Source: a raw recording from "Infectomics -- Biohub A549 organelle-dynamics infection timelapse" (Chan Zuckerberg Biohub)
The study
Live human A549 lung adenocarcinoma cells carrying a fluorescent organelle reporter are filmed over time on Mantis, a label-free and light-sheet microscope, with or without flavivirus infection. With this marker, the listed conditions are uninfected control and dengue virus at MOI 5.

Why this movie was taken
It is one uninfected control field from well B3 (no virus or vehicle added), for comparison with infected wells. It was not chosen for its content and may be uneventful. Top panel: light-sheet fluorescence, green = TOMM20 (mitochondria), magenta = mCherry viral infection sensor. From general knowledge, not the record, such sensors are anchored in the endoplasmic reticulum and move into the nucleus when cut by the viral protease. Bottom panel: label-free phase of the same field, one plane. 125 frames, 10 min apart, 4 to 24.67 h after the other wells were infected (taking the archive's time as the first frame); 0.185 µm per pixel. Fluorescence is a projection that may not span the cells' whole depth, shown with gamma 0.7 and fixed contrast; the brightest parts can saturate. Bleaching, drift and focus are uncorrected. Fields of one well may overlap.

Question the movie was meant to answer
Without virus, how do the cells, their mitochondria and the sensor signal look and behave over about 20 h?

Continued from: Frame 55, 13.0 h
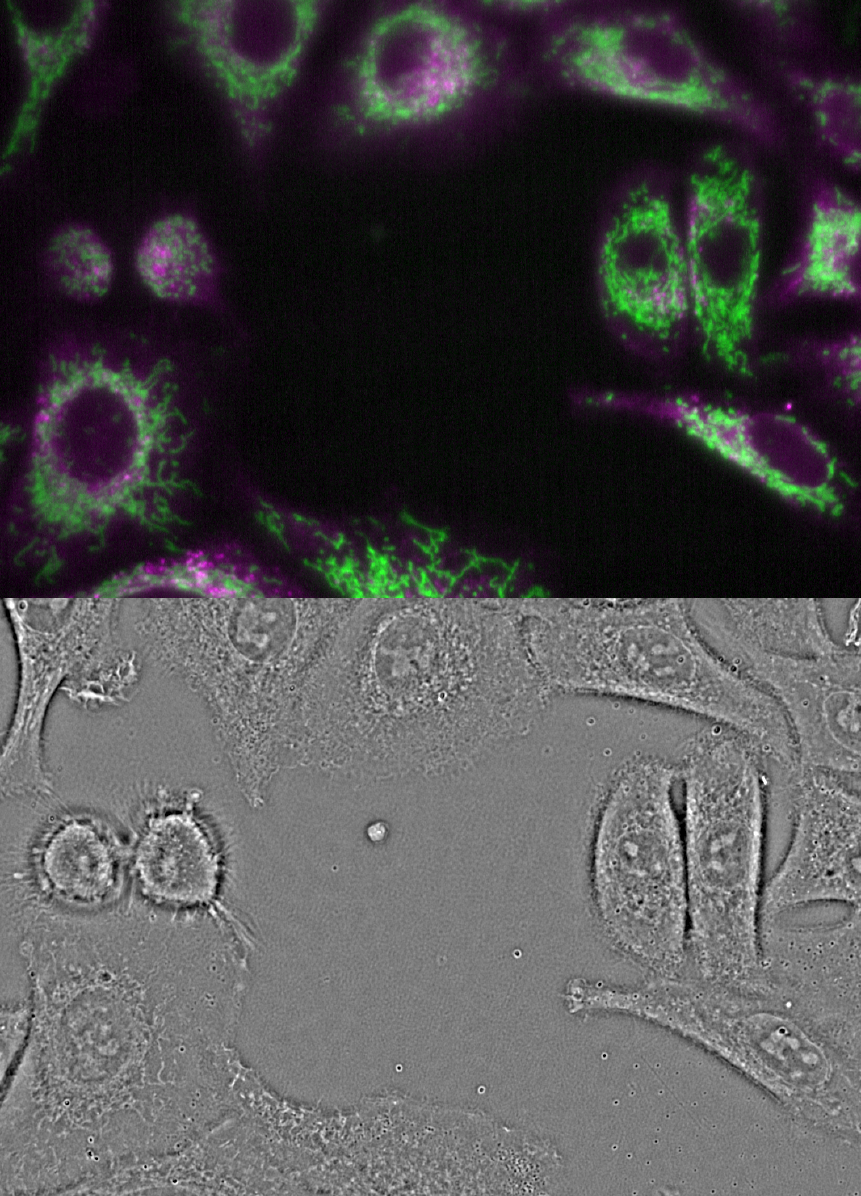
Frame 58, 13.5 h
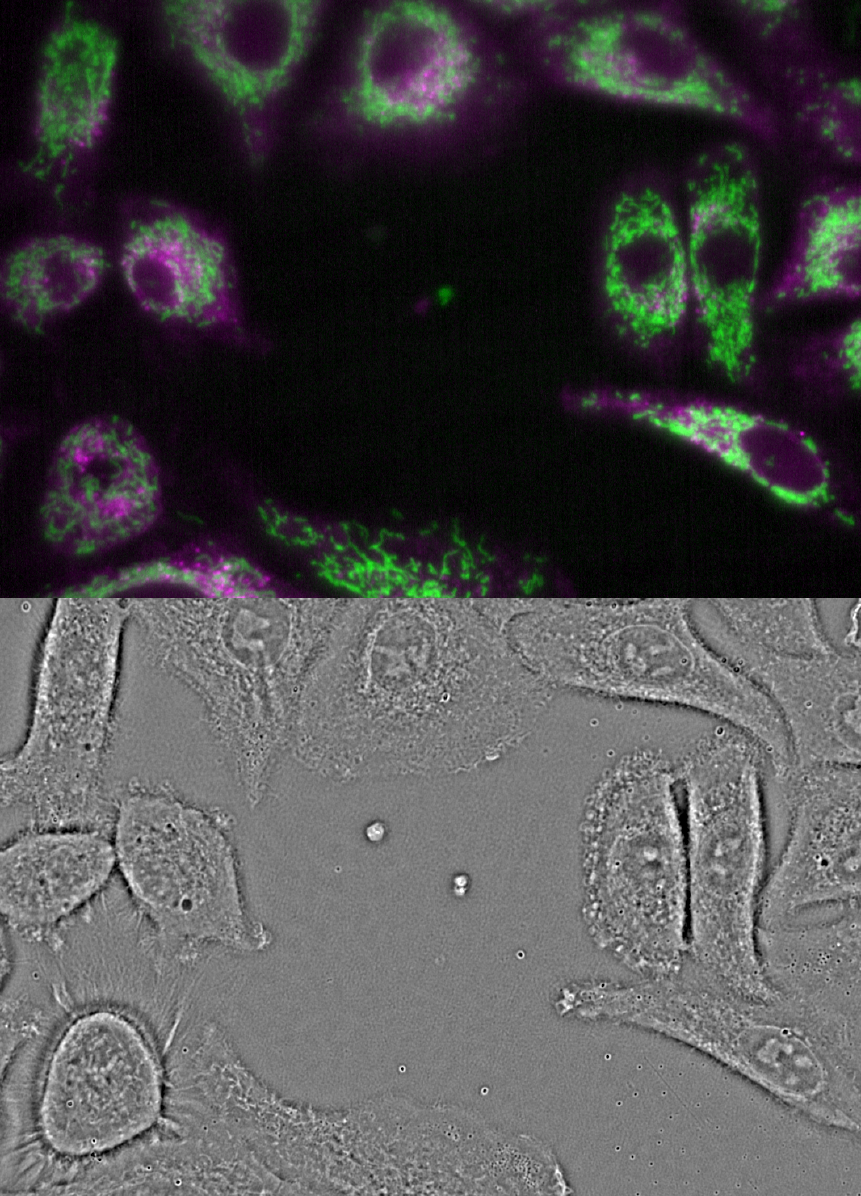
The large cell below the new daughters enters mitosis. Its nucleus is still intact at 13.2 h, although its nucleoli have faded, which fits prophase. By 13.3 h mitochondria and sensor-labelled material invade the former nuclear space while the cell is still broad, so envelope breakdown precedes most of the rounding. By 13.5 h the cell is a compact dome held by radial retraction fibres. Two sensor-rich patches flank a dark centre, perhaps membranes gathered at spindle poles around unlabelled chromosomes.

The isolated cell's daughters re-form sensor-excluding nuclei by 13.2 h and flatten, while their mitochondria lengthen from granules into short threads, probably through renewed fusion as well as less crowding. Both stay joined at a narrow point, suggesting abscission is incomplete. The right daughter spreads toward its earlier retraction fibres, which may guide it.

The upper-left cell's body follows its tip into the gap, and its lamella meets the daughters. The compact pair's left member, which already had a narrow ruffling edge, widens it into a broader granular fringe.

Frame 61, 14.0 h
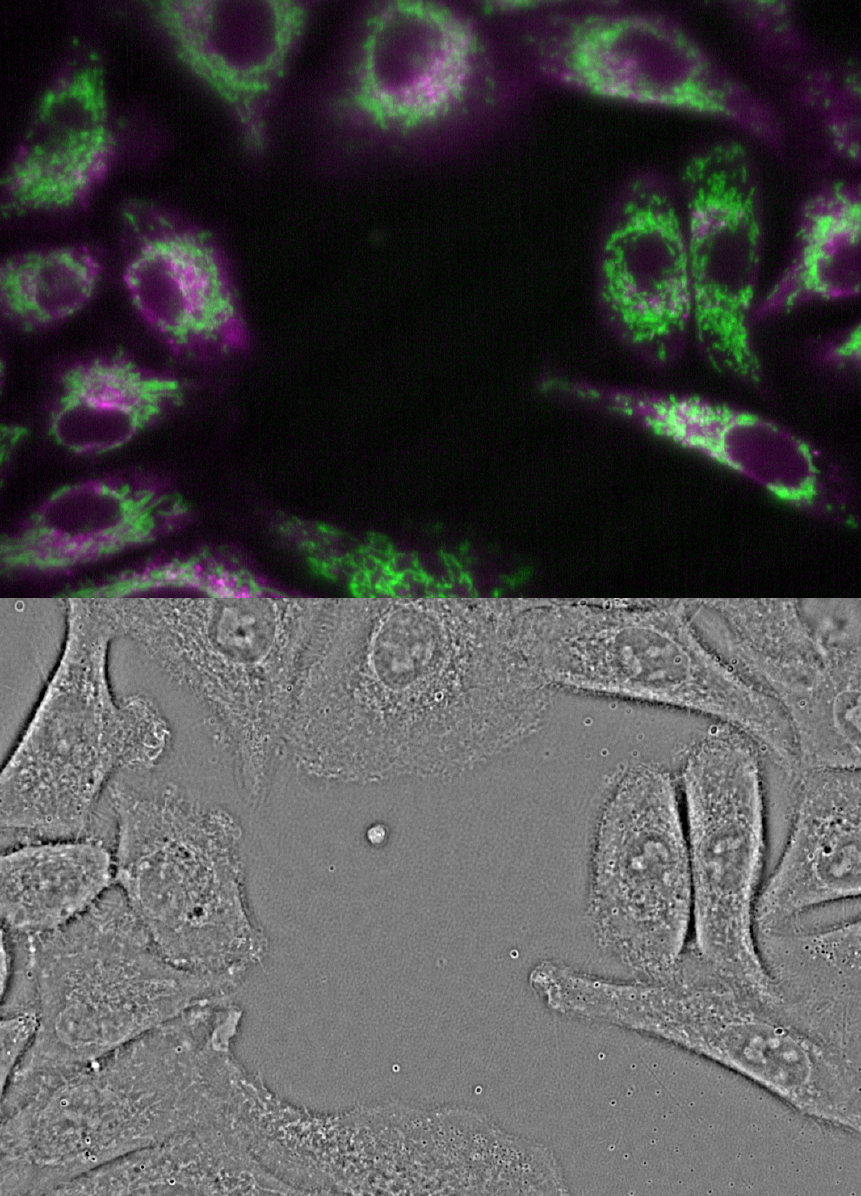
The large lower cell completes division, and its daughters return to interphase architecture within about 20 min. Between 13.5 and 13.7 h it cleaves into an upper, blebbing daughter and a broader lower one, joined at a waist. The daughters separate roughly along the axis of the earlier sensor patches, supporting their spindle-pole reading. By 13.8 h both have flattened over ground previously crossed by retraction fibres, probably using retained adhesions. By 14.0 h sensor-excluding nuclei are sharp: the upper daughter gathers ER-like sensor signal and mitochondria on one side of its nucleus, perhaps around its centrosome. A phase-bright dot on their shared border may be a midbody.

Short mitochondrial threads are already visible in the rounded mother and longer, aligned ones at 13.8 h, so fragmentation was incomplete here and spreading probably helps straighten them.

The earlier daughters remain joined at a point while the right one broadens. The upper-left cell pushes out a ruffling side lobe after 13.8 h, and the compact pair's left member loses its edge ruffles.

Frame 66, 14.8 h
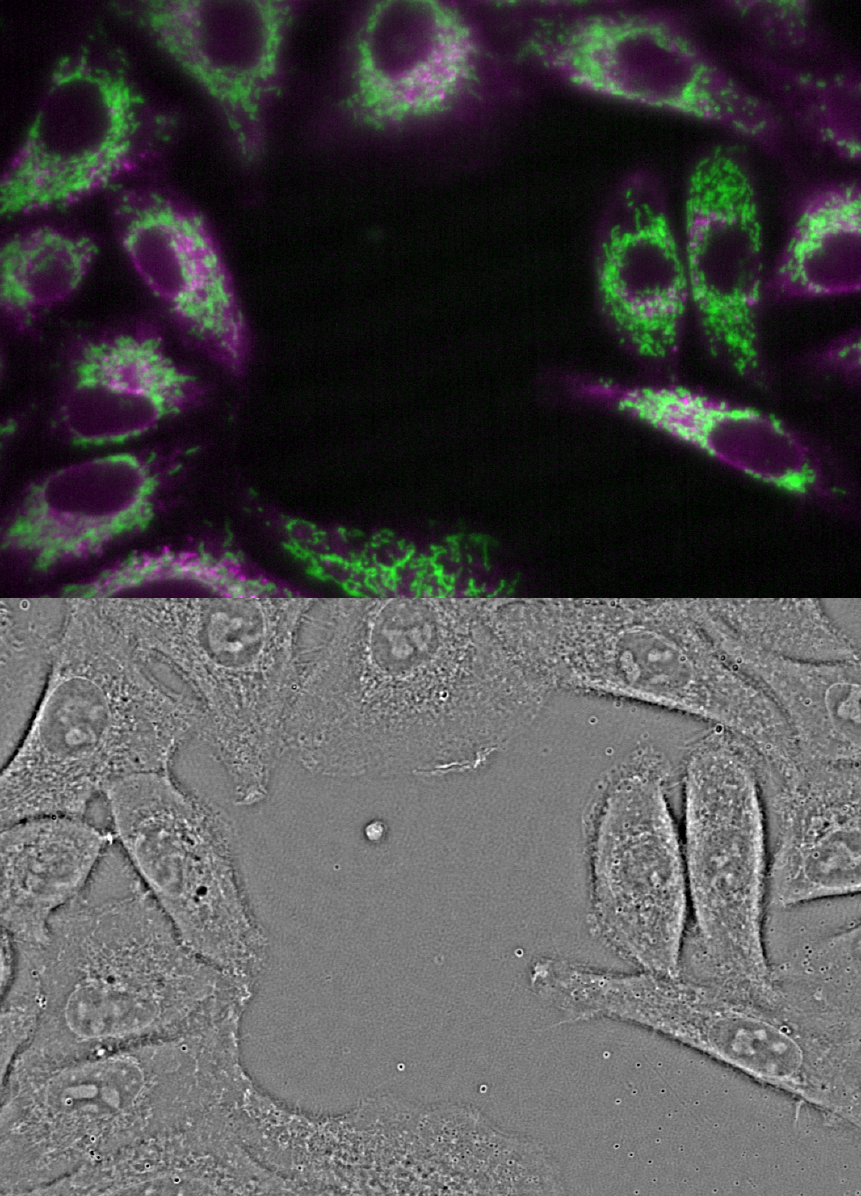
Post-mitotic cells are finishing their return to interphase and becoming polarized. In the large lower cell's daughters, distinct nucleoli emerge mostly by about 14.3 h, then remain; this probably marks resumed ribosomal RNA synthesis. Their mitochondria and ER-like sensor signal concentrate on opposite sides, away from the sister, supporting organization around centrosomes inherited from opposite spindle poles. Their nuclei still largely exclude the sensor, with a haze only about a quarter as bright as the perinuclear signal.

The isolated cell's right daughter reverses its broadening. Between 14.2 and 14.5 h it narrows, with its nucleus and mitochondria aligned along a new long axis, probably through contraction and microtubule realignment. A narrow junction with a phase-bright spot still joins its sister, so abscission remains unconfirmed after nearly two hours.

The upper-left cell's ruffling lobe resolves into a smooth lamella against its neighbours by about 14.5 h, as its body flattens and mitochondria surround its nucleus. In the compact pair, the left member narrows for about half an hour while the cleft stays open without clear lasting widening. Below them, mitochondria leave the narrow process late in the interval while its tip stays anchored.

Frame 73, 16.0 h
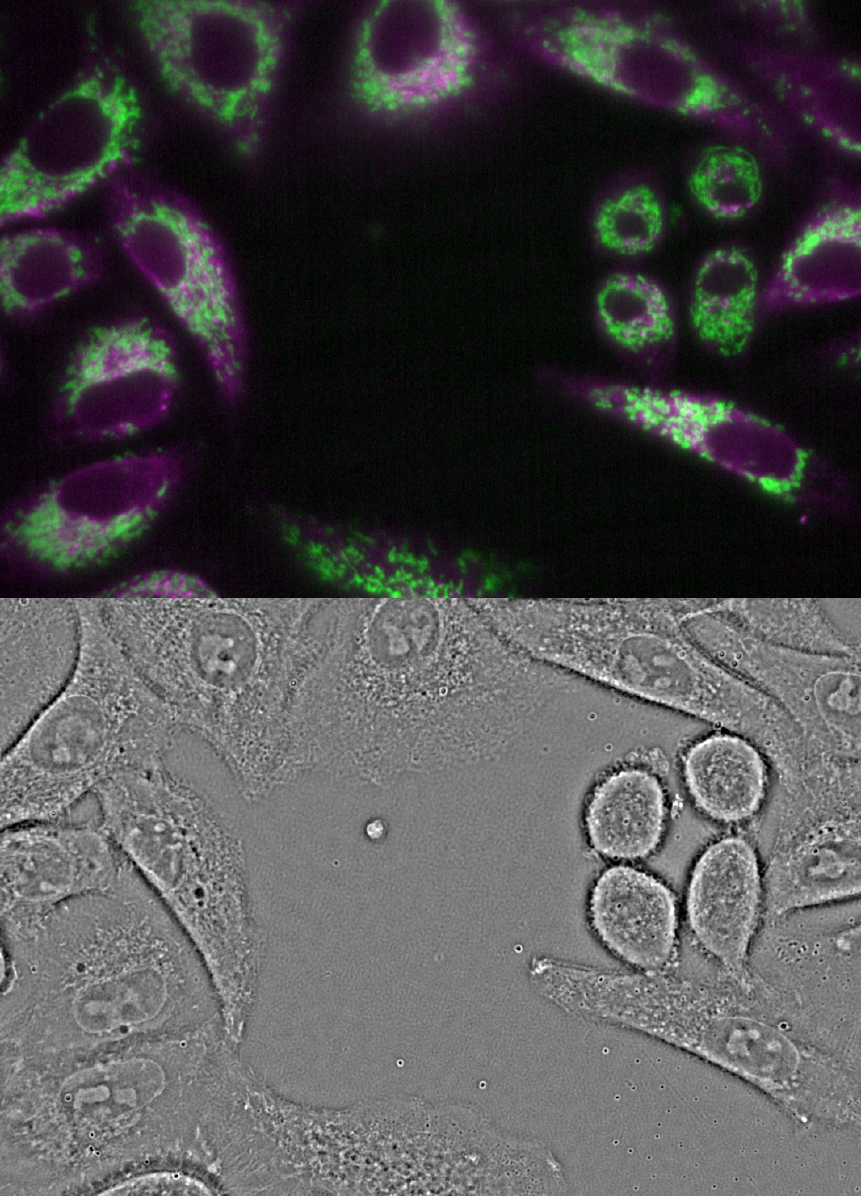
Both members of the compact pair divide almost in step, making it likely that they are sisters born about one cell cycle earlier, before filming began. They were therefore probably never failing to respread, but growing through interphase in a compact form. Both still have distinct nuclei at 15.0 h, thicken by 15.2 h and are round by 15.3 h, as mitochondria crowd into the former nuclear space. By 15.7 h there are four daughters, each pair lying along its mother's former long axis, as expected when cell shape or retained adhesions orient the spindle.

Mitochondria are shared roughly evenly. Clear spaces ringed by TOMM20 sharpen by 16.0 h, consistent with nuclear re-formation, yet the daughters stay largely round, unlike the earlier ones that flattened within 20–30 min. Nuclear recovery can thus precede spreading, and weak spreading may be a trait of this lineage.

At the lower edge, another cell draws in its mitochondria and gains a thick phase edge by 16.0 h, probably entering mitosis. The isolated cell's right daughter lengthens further, but abscission remains unresolved.

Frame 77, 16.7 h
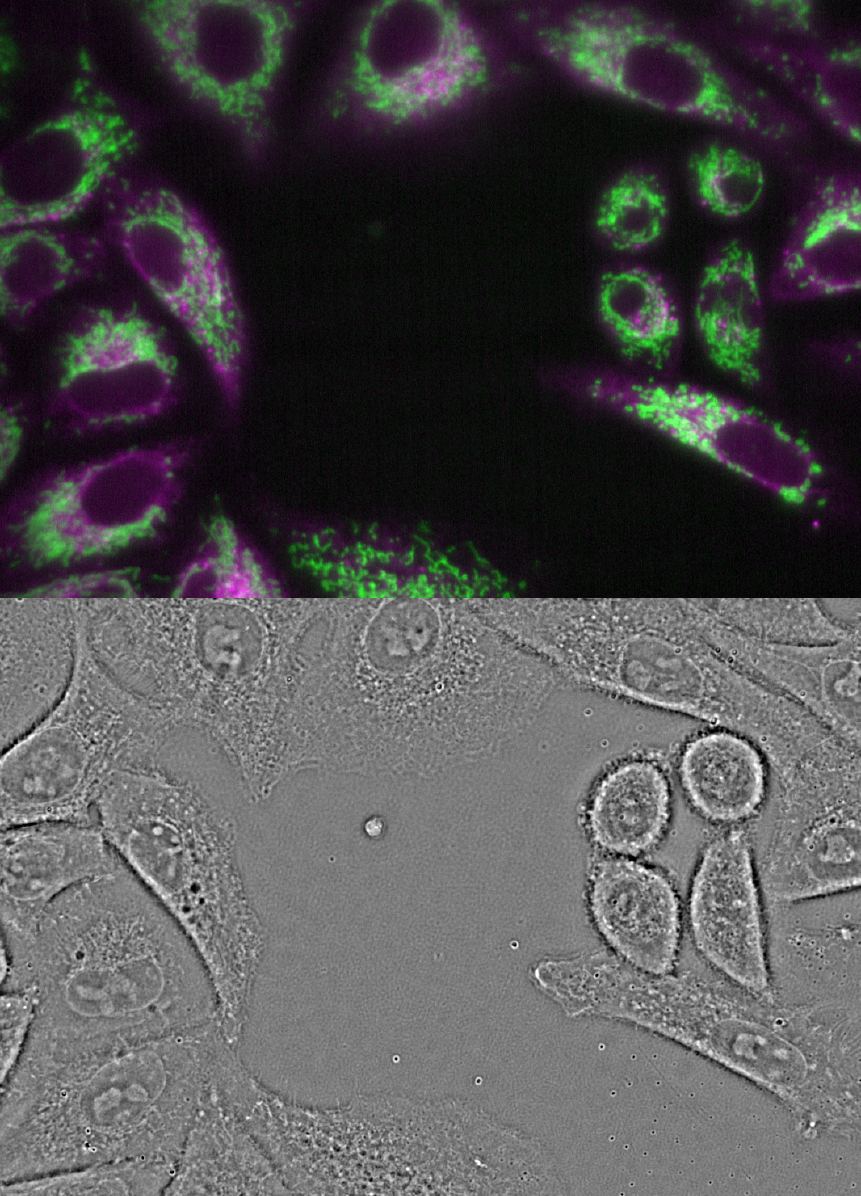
The cell at the lower edge almost certainly completes mitosis. It is still a rounded dome at 16.2 h, but by 16.3 h two cells lie there, and one has already pushed a pointed lamella up between its neighbours. Respreading thus begins within about 10 min, probably along retained adhesions. By 16.5 h the pointed daughter has a bright sensor cluster beside a nucleus that largely excludes the signal. The cluster probably reflects ER or lysosomal material gathered near the centrosome. The other daughter looks dimmer, but both are cut off by the field edge, so unequal inheritance is unproven.

The four compact daughters spread unequally. The lower right one tapers into a triangle by 16.2 h and its mitochondria spread along the new axis; the other three stay thick and rounded, though nucleoli reappear in the lower left one. This supports nuclear recovery preceding spreading, but its sibling's elongation shows that compactness is not a fixed lineage trait.

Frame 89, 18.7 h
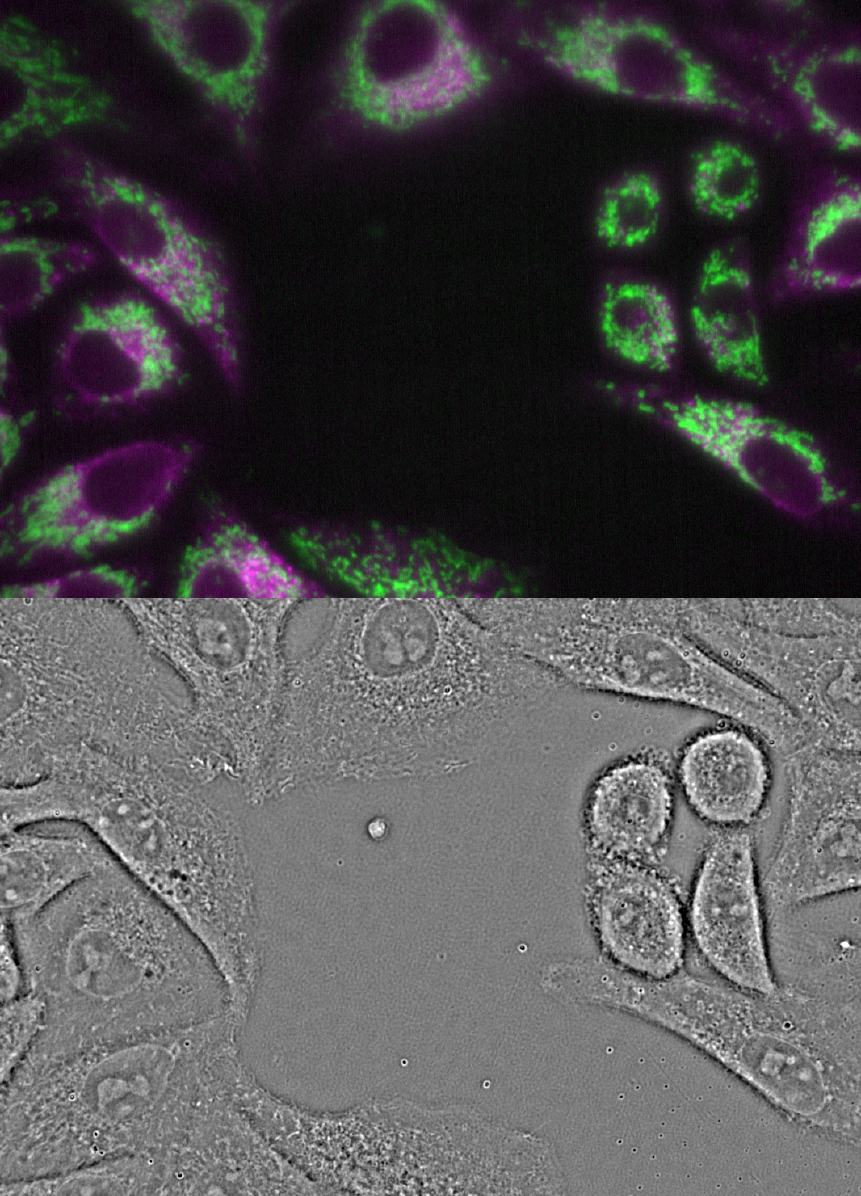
The cells spend these two hours in interphase, with no clear division, mainly adjusting polarity and contacts. In the upper daughter of the large lower cell, the nucleus becomes rounder as the mitochondrial cap swings from its upper side to its upper right flank, mostly between 17.3 and 17.7 h. ER-like sensor signal moves with it, so probably the microtubule-organizing centre and nucleus shift relative to each other. The post-mitotic sister-opposite arrangement is therefore not fixed.

At the left margin, a thick cell withdraws gradually: its nucleus is still in view at 17.5 h, its granular body is leaving by 17.8 h, and by 18.7 h only a tapering strand, probably its trailing process, reaches the isolated cell's right daughter. A very flat cell with long mitochondrial threads covers the vacated ground, suggesting exchange of neighbours. In the right daughter, mitochondria and sensor overlap the nucleus from about 17.3 to 18.0 h, then partly clear, again transient without virus.

The compact four remain thick, about three hours after division, strengthening inherited weak spreading as a tendency. The triangular one keeps its shape, but its mitochondria gather along one side and the base.

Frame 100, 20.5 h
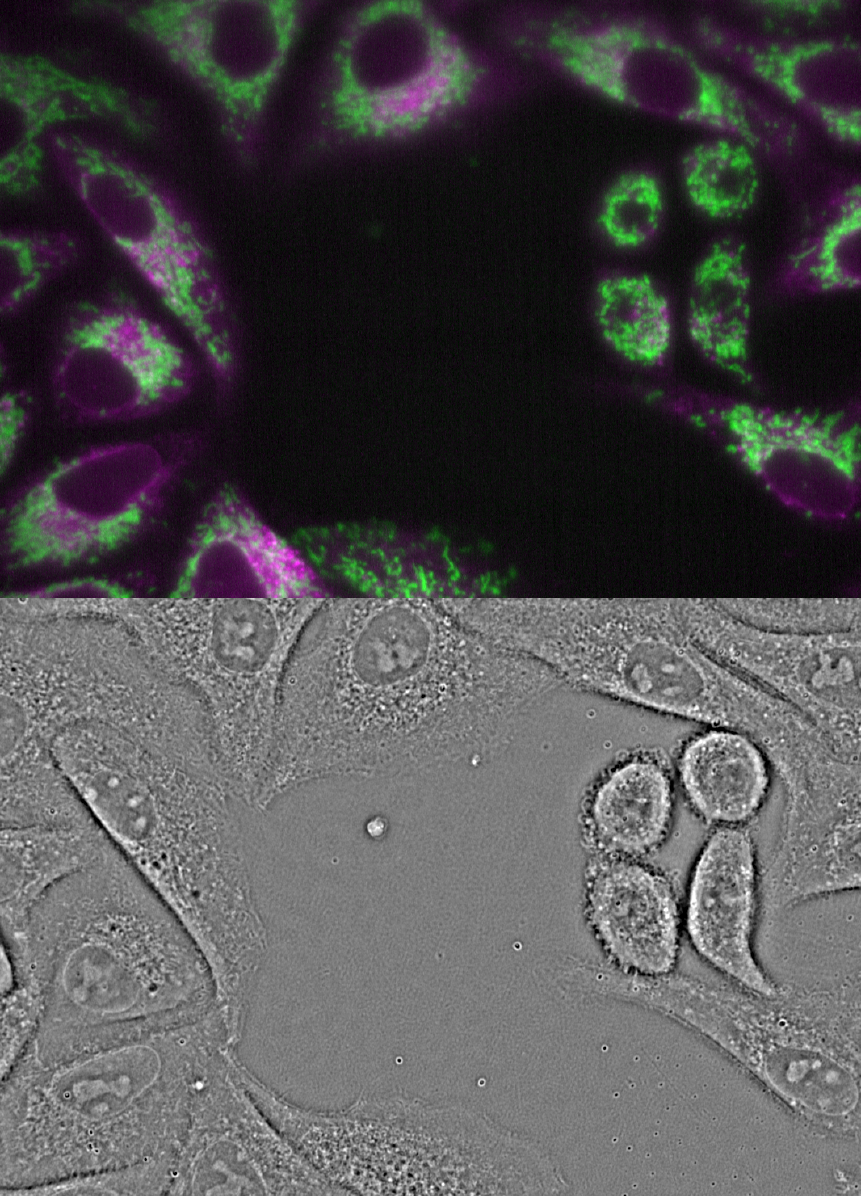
The cells remain in interphase with no division visible, and they mainly shift adhesions and internal polarity. The strand running from the left margin to the isolated cell's right daughter thins to a fibre by 20.3 h and is gone by 20.5 h. It is probably the last trailing process of the thick cell that withdrew earlier, letting go of its neighbour, although its owner cannot be traced with certainty. The right daughter's own upper end persists, reaching about 10 µm beyond its nucleus, and its free border becomes smooth. Its mitochondria stay in a narrow band down the cell's long axis, so losing this contact does not visibly shorten the cell or change its axis.

In the cell below the compact four, mitochondria shift from the process side of the nucleus to its upper flank, mainly between 19.0 and 19.7 h. The process stays in place but is left with few of them. The bare side of the nucleus keeps a thin sensor rim, consistent with nuclear envelope continuous with ER, while its interior stays dim.

The compact four are still thick nearly five hours after division. In the triangular one, mitochondria surround the nucleus by 19.7 h, then partly overlap it, so its one-sided arrangement was temporary.

